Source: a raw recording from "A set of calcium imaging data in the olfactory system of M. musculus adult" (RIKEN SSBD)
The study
In vivo two-photon GCaMP imaging of the adult mouse olfactory system (sensory neuron cell bodies, their axon terminals in glomeruli, and mitral/tufted cells), comparing activity during different kinds of nasal airflow and during odors at several dilutions.

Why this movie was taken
It is one trial of a series pairing guaiacol or acetophenone with periodic airflow (one artificial sniff per 0.6 s) or continuous airflow. Here: guaiacol 1:1000, continuous airflow (both inferred from file labels; the odor itself may be pulsed). Target: olfactory bulb mitral/tufted cells, dendrites in glomeruli (inferred); GCaMP variant not recorded. Both panels show the same 509 x 24 µm strip, 0.66 µm per pixel. Top: fluorescence in gray, fixed contrast, lightly smoothed. Bottom: dF/F against the mean of 47-52 s, 4 µm blur: black no change, red +30%, yellow +80%, white +150% or more, blue -25%, cyan -50%. 207 frames, 0.106 s apart, each the mean of 3 scans, cover 47.0-68.8 s of a 76 s recording. Stimulus times are not recorded; onset at about 54 s is inferred from signals in sampled trials of the series. No motion or bleaching correction; detector offset not subtracted, which affects dF/F size. The strip shows only a narrow part of the tissue.

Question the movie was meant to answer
Does fluorescence along the strip change during an odor trial under continuous airflow, and if so where, when and in which direction?

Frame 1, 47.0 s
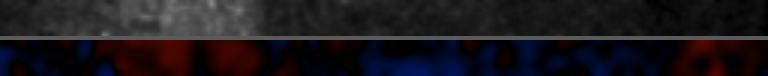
Mitral and tufted cells are the output neurons of the olfactory bulb. Each usually sends one apical dendrite into a single glomerulus, where it branches into a tuft and receives glutamate from the axons of sensory neurons that share one odorant receptor. Periglomerular and other interneurons inhibit both partners, so an odor can raise calcium in one glomerulus and lower it in its neighbor. GCaMP reports that calcium, which enters through glutamate receptors and voltage-gated channels as the dendrites depolarize and spike. Sniffing normally delivers odor in pulses, and nasal airflow alone can drive some sensory neurons mechanically. Continuous flow removes the rhythm of the air, although the odor itself may still be pulsed, so the trial probes how the output cells handle guaiacol without rhythmic airflow.

The system is now in its pre-odor state, about 7 s before the inferred onset. One stretch of neuropil, roughly 90 µm wide, has the highest resting fluorescence, probably a dendritic tuft in a glomerulus with dense GCaMP expression or higher resting calcium; the dimmer tissue beside it may be sparsely labelled. That bright stretch sits slightly above its baseline mean and a middle stretch slightly below. These weak departures could be spontaneous activity, but a single frame cannot separate them from photon noise, especially in dim tissue.

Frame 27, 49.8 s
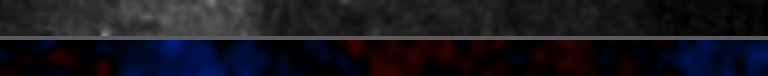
The output neurons remain in their pre-odor state, with no lasting rise or fall in calcium anywhere along the strip. The bright, probably glomerular, stretch wavers around its mean: up about 10% at 48.0 s, slightly below by 48.4 s, weakly up at 49.3 s and about 5% below at 49.8 s. The middle stretch also changes sign, and is sometimes opposite to its neighbor.

Because the two halves of the bright stretch shift together, photon noise alone looks unlikely for its larger swings, and the landmarks hold position, so sideways movement is not their source. In other work, mitral and tufted cells sharing a glomerulus are strongly correlated [PMC13066794], so shared spontaneous activity is a plausible guess. The swings keep no regular beat. In a companion trial with periodic airflow, the same stretch swings by about 30% every 0.6 s before the odor, probably because sensory neurons respond mechanically to nasal air pressure [PMC8007577]; that drive is missing here, as continuous flow should ensure. This wavering sets the bar: an odor response must be larger or last longer.

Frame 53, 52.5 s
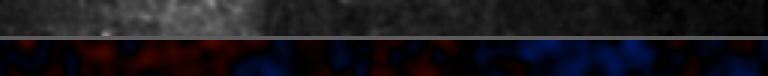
The output neurons are still in their pre-odor state, and no stretch of tissue holds a rise or fall in calcium. The liveliest part is now the dim neuropil well beyond the bright tuft. There, a patch roughly 80 µm long, about the size of a glomerulus, dips at 50.2 s, rises modestly at 50.7 s, dips again at 51.6 s and is weakly low at 52.5 s. The bright stretch changes less and on a different schedule, ending slightly raised.

Because neighboring stretches swing at different moments, a uniform change in illumination is unlikely. The two halves of the patch move together, as expected if separate glomerular circuits each have their own spontaneous input. The swings, about 7% and lasting 0.2-0.4 s, could be brief bursts if this GCaMP is a fast variant, but would be too quick for a slow one. The bright landmarks stay in place, which argues against sideways movement, but slight shifts in depth remain possible, and in dim tissue small absolute changes become sizeable fractions.

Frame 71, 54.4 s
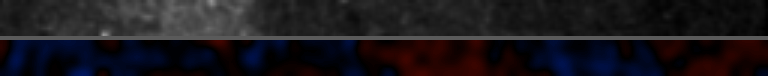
One dim stretch of neuropil in the middle of the strip flickers up twice, coherently over about 95 µm, roughly one glomerulus. Its calcium rises to about 8-10% at 53.5-53.8 s, returns to baseline by 54.0 s, rises again to about 10% at 54.1-54.3 s and is fading by 54.4 s. Each rise lasts only 0.3-0.4 s, so these look like two brief bursts of dendritic calcium, not one held response. They exceed this stretch's own earlier wavering of about 6%, but only match the largest swing the bright tuft made.

The edges stay in nearly the same place while the bright tuft and the tissue on the far side show no matching rise, which argues against tissue movement. Mitral and tufted dendrites sharing one glomerulus were probably driven together, perhaps by sensory axons or a spontaneous burst amplified by their coupling. The first rise precedes the inferred onset of about 54 s, and fluctuations of similar size occur in this stretch before the odor in companion trials, so spontaneous activity is the likelier reading, though an early odor response cannot be excluded.

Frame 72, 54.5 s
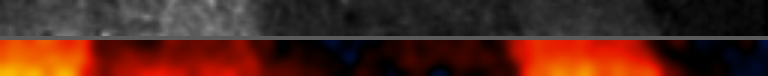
Guaiacol has probably now reached the sensory neurons, because the output neurons switch on abruptly. Within about 0.1 s, calcium jumps in two stretches that were near or below baseline: one at the strip's end beside the bright tuft (about 60 µm visible, cut off by the field), and one about 95 µm long, in the dim neuropil beyond the middle. Both reach roughly 40-70%, far above the earlier wavering. The bright tuft rises less, about 15-30%, but from a higher resting signal, so its absolute gain may be closer to theirs than the percentages suggest.

The sharp borders, glomerular size and near-silent far end suggest separate glomeruli whose receptors respond differently to guaiacol. Near-simultaneous onset points to shared timing from sensory axons, perhaps sharpened by coupling within each tuft. Landmarks hold position, so sideways movement is unlikely.

The middle stretch, which rose earlier, stays only weakly raised, so that rise now looks more like spontaneous activity than the start of this response.

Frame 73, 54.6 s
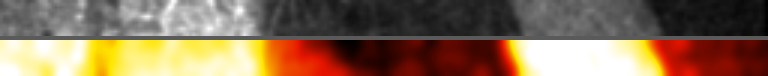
The output neurons are now strongly recruited in at least three tufts. Within one more 0.1 s step, the strip's end stretch reaches about 140% and the far responsive stretch passes 150%, where the dF/F scale tops out and hides its peak. The bright tuft jumps from 15-30% to about 100-140%, only slightly behind them, by roughly 0.03 s on the way up. Its smaller rise one step earlier therefore reflects this short lag more than weaker drive, and its high resting signal probably makes its absolute gain the largest. So steep a rise suggests synchronized sensory input driving dendritic spikes, with shared excitation and GCaMP's cooperative calcium binding probably steepening it.

A narrow, less active seam separates the end stretch from the bright tuft, as expected for neighboring glomeruli. The middle stretch stays only weakly raised, except for a flank fading over about 50 µm from the bright tuft. That graded flank, and a new 10-25% rise at the far end, could be weak dendritic responses or out-of-focus fluorescence.

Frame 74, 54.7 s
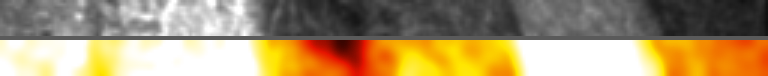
Guaiacol now recruits output neurons almost along the whole strip, in a second, later wave. The middle stretch, about 100 µm long, jumps in one 0.1 s step from roughly 10% to 50-85%, and the far end climbs from 10-25% to about 50-60%. Both start their steep rise about 0.2 s after the first tufts, while the bright tuft largely passes the top of the scale.

A narrow wedge between the bright tuft's flank and the middle stretch stays much lower, near baseline at its darkest. Light spreading from the bright tuft therefore cannot explain the middle rise; this is probably a separate glomerulus, with the wedge a sparsely labelled border. The far end lacks such a gap, so blur may still contribute there.

I read these stretches too early as weak responders: they differ in timing as well as strength. In other work, less sensitive receptors respond later as odor builds up; early inhibition from periglomerular cells could also delay firing.

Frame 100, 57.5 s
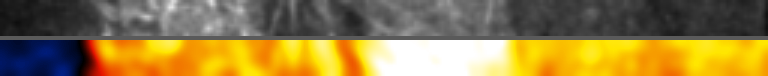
The output neurons no longer respond as one, and most of them now beat. The bright tuft, its flank, the far responsive stretch and the far end pass through a calcium wave every 0.6 s, five by 57.5 s. The bright tuft swings between peaks of roughly 150-170% and troughs of 55-85%, losing most of each wave within 0.3-0.4 s. No such beat existed before the odor, although airflow is labelled continuous. Companion continuous-airflow trials, with either odor, also beat only during the odor, so the odor itself is probably pulsed.

The far end runs about 0.1 s behind the far responsive stretch, so blur from that neighbor is not its main source.

The middle stretch beats only at first. Its troughs climb from about 70% at 55.2 s to 155% at 57.5 s, as if each pulse adds to activity that tuft excitation keeps alive.

The end stretch drops out: it decays with only faint shoulders at later pulses, crosses baseline near 56.8 s and is 5-10% below by 57.5 s. Inhibition could do this, but in other work suppressed mitral/tufted calcium nearly always accompanied reduced glutamate input [PMC8059884].

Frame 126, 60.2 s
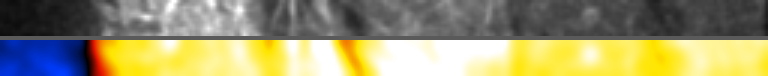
The output neurons settle into three modes: a steady 0.6 s beat, a held plateau and deepening suppression. Five more waves rise in the bright tuft, its flank, the far responsive stretch and the far end between 57.6 and 60.2 s. They weaken as they go: the bright tuft's peaks slip from about 150% to 125% and its troughs from about 70% to 35%, as receptor adaptation or growing inhibition would cause. Averaged over waves, the far responsive stretch leads the bright tuft by about 0.02 s and the far end trails it by about 0.07 s, here and in the repeat trial. Each glomerulus thus probably keeps its own delay to a shared drive; in other work, glutamate input also differs by tens of milliseconds between glomeruli [PMC8059884].

The middle stretch holds about 150-170% with only a faint ripple, so its activity bridges the pulses. The end stretch sinks from about -10% to nearly -20% without a clear beat, favoring sustained inhibition or lost sensory drive.

A round body about 12-15 µm wide, probably a tufted or periglomerular soma, keeps about 85% at 59.3 s while surrounding neuropil falls near 50%; calcium may clear more slowly there.

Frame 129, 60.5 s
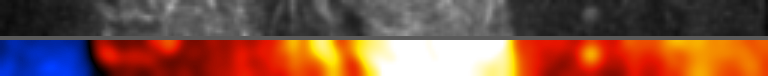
The output neurons of the bright tuft and the far responsive stretch are losing drive together after their tenth wave, and their calcium falls lower than at any moment since they switched on. Both drop from about 110% to 20-30% in 0.3 s. That is close to the pace of earlier falls between waves, so spiking probably ceased as it does between pulses, with calcium then cleared from the dendrites. The difference is depth: the previous troughs stopped near 35-40%. The end of an odor pulse is the simplest cause; a volley of shared inhibition is another. The middle stretch stays at the scale top and landmarks hold position, so a focus shift is unlikely; its neurons either keep their input or keep themselves active.

The far end keeps about 50-60%, as expected from its habitual lag of about 0.1 s, and the round soma-like body again stays above its surroundings, supporting slower clearance there. The end stretch remains suppressed near -20%.

So brisk a fall shows that this GCaMP can follow calcium changes over a few tenths of a second.

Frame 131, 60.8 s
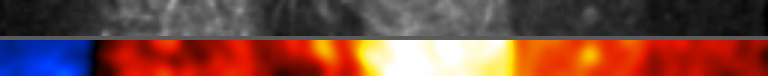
The output neurons of the bright tuft and the far responsive stretch pass through their deepest trough and begin to recover within about 0.1 s. The bright tuft's calcium first falls from about 20% to near 5%, then returns to about 25%. The far responsive stretch dips less, then climbs to about 45%, together with its soma-like body. This upturn is late and sluggish: the ten waves began 0.6 s apart, but when the next was due, near 60.65 s, the bright tuft was still at its floor. The repeat trial shows the same late upturn. A weaker, delayed pulse could cause it; so could rebound as odor-evoked inhibition lifts, which is proposed to drive off responses in other work [PMC13066794].

The far end follows another schedule, still declining from about 55% to 20-25% as its neighbor rises. The flank beside the bright tuft also keeps fading while that tuft recovers, so out-of-focus light from it is not the flank's main source. These opposite changes, with landmarks in place, make a brightness or focus change unlikely.

The middle stretch eases slightly below the scale top in places; the end stretch stays suppressed near -20%.

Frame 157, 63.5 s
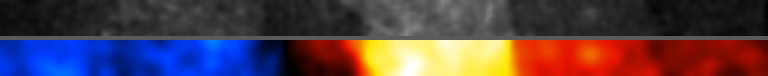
The bright tuft's output neurons now switch from beating to suppression, as the end stretch did about 5 s earlier. Their late upturn peaks near 70% at 61.0 s, calcium then falls to 10-15% by 61.7 s, crosses baseline near 62.0 s and sinks more slowly to about -20%. No further wave follows in any stretch. Companion trials with either odor turn at about the same time, so odor delivery probably ended near 60.5 s. Clearance of the last burst explains the fast fall, but going below baseline means losing resting calcium, probably through inhibition or loss of tonic sensory input. Bleaching is at most a small part: with acetophenone the same tuft sits about 10% above baseline at this time.

The far responsive stretch shares the upturn more strongly (about 80%, held to 61.3 s), then declines gradually to about 35% with its soma-like body. The far end and the flank do not share it, so a simple eleventh odor pulse reaching everything is unlikely.

The middle stretch eases only from about 145% to 120%, so its neurons probably fire on after the odor. The end stretch deepens to about -25%.

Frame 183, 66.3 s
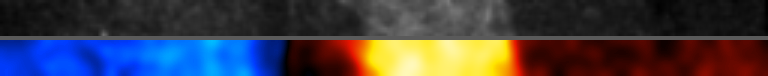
The output neurons of the far responsive stretch are winding down, and no new wave appears. Their calcium slides from about 35% to 25% by 64.5 s and to just under 10% by 66.3 s. They lost far more within 0.3 s at 60.5 s, so clearance alone should be quicker; firing or synaptic input is probably fading gradually. The soma-like body falls roughly in step with the neuropil around it and nearly blends in after about 65.8 s, so this slow decline reflects waning activity more than slow somatic clearance. The far end falls less, to about 10-15%.

The bright tuft's suppression deepens from about -23% to -37%, strongest toward its flank, while the end stretch holds near -24%. Companion acetophenone recordings show no comparable loss in this tuft over the same seconds, so bleaching explains little of it.

The middle stretch eases only to about 90-110%, within unchanged borders. Its neurons probably still receive lingering input or sustain firing through tuft excitation; in other work, odor-specific activity persists in bulb output dendrites for seconds after the odor [PMC13066794]. Without stimulus times, these cannot be separated.

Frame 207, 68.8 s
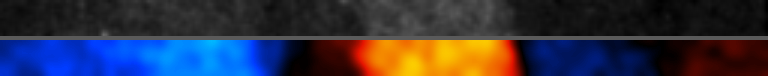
The output neurons of the far responsive stretch now become the third group to pass from excitation to suppression. Their calcium drops from just under 10% to baseline by about 67.1 s, goes below it near 67.4 s and reaches roughly -5 to -10% by 68.0 s. The end stretch crossed baseline near 56.8 s and the bright tuft near 62.0 s, so each glomerular circuit probably reaches its own balance of fading sensory drive and inhibition. Neither of those tufts deepens further, and the far end, though slipping from about 12% to 6%, stays above baseline, so uniform bleaching is unlikely to explain the new drop.

The middle stretch finally gives up its plateau, easing from about 90-110% to 55-70%, mostly after 67.1 s. This is still far slower than the earlier 0.3 s collapses, so its neurons are probably still firing, at a falling rate. Adaptation or lingering activity after odor removal could explain this.

Guaiacol's probable effect is thus excitation almost everywhere, as ten waves in most stretches and a plateau in the middle, then suppression in three stretches at different times, with the middle staying active long after the waves end.

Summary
Mitral and tufted cells carry odor information out of the olfactory bulb. Their apical tufts receive sensory input within glomeruli, while interneurons restrain them; GCaMP reports the resulting calcium. From 47.0 to 54.4 s, calcium only wavered around baseline without a regular beat, including two brief rises of about 10% in the middle stretch. At 54.5 s, probably as guaiacol reached the nose, the end stretch, bright tuft and far responsive stretch began a steep rise; the middle stretch and far end followed about 0.2 s later.

Output then diverged. The bright tuft, its flank, the far responsive stretch and the far end passed through ten waves, one every 0.6 s, until about 60.5 s. The end stretch stopped following and fell below baseline near 56.8 s. The middle stretch's early waves fused into a plateau, easing to 55-70% by 68.8 s. After a last late upturn at 61.0-61.3 s, the bright tuft and far responsive stretch crossed below baseline near 62.0 and 67.4 s. Each glomerular circuit probably reaches its own balance between sensory drive and inhibition, although the tissue's glomerular borders were not independently marked.

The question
Yes, fluorescence changes along nearly the whole strip, in both directions. It rises abruptly from 54.5 s, beats at 0.6 s in most stretches until about 60.5 s, and at 68.8 s is suppressed in three stretches, high in the middle and slightly raised at the far end. The end stretch is already below baseline while the others still beat.

The movie answers where, when and in which direction clearly for this strip, and the repeat trial shows nearly the same sequence. The odor matters: acetophenone in the same continuous airflow suppresses the bright tuft and drives the end stretch throughout. Continuous air alone produced no beat before the odor, so the beat probably comes from pulsed odor, but stimulus times are unrecorded and there is no odor-free trial. Some peaks are hidden by the scale and detector offset affects sizes; bleaching is probably minor, since the same stretches return to or stay near baseline after acetophenone.

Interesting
1. Most stretches beat together every 0.6 s although the airflow is labelled continuous, with the far responsive stretch about 0.02 s ahead of the bright tuft and the far end about 0.07 s behind. The rhythm is certain; pulsed odor is its likely but unrecorded cause. Record odor concentration, airflow and respiration, and image sensory axons to see whether the delays arise in the nose.

2. Suppression arrives at different times: near 56.8, 62.0 and 67.4 s, in the same order in the repeat. Inhibition or loss of sensory input could set each delay; in other work, falling mitral/tufted calcium usually accompanied falling glutamate input [PMC8059884]. Image glutamate and sensory terminals, and block GABA receptors locally.

3. The middle stretch starts late, fuses its waves within about 3 s and stays active longest. A less sensitive receptor could explain the delay, and recurrent tuft excitation the fusion and persistence. The timing is clear; this mechanism is a guess. Vary guaiacol concentration and pulse length, then compare axon terminals with mitral/tufted dendrites: activity outlasting sensory input would favor circuit persistence.

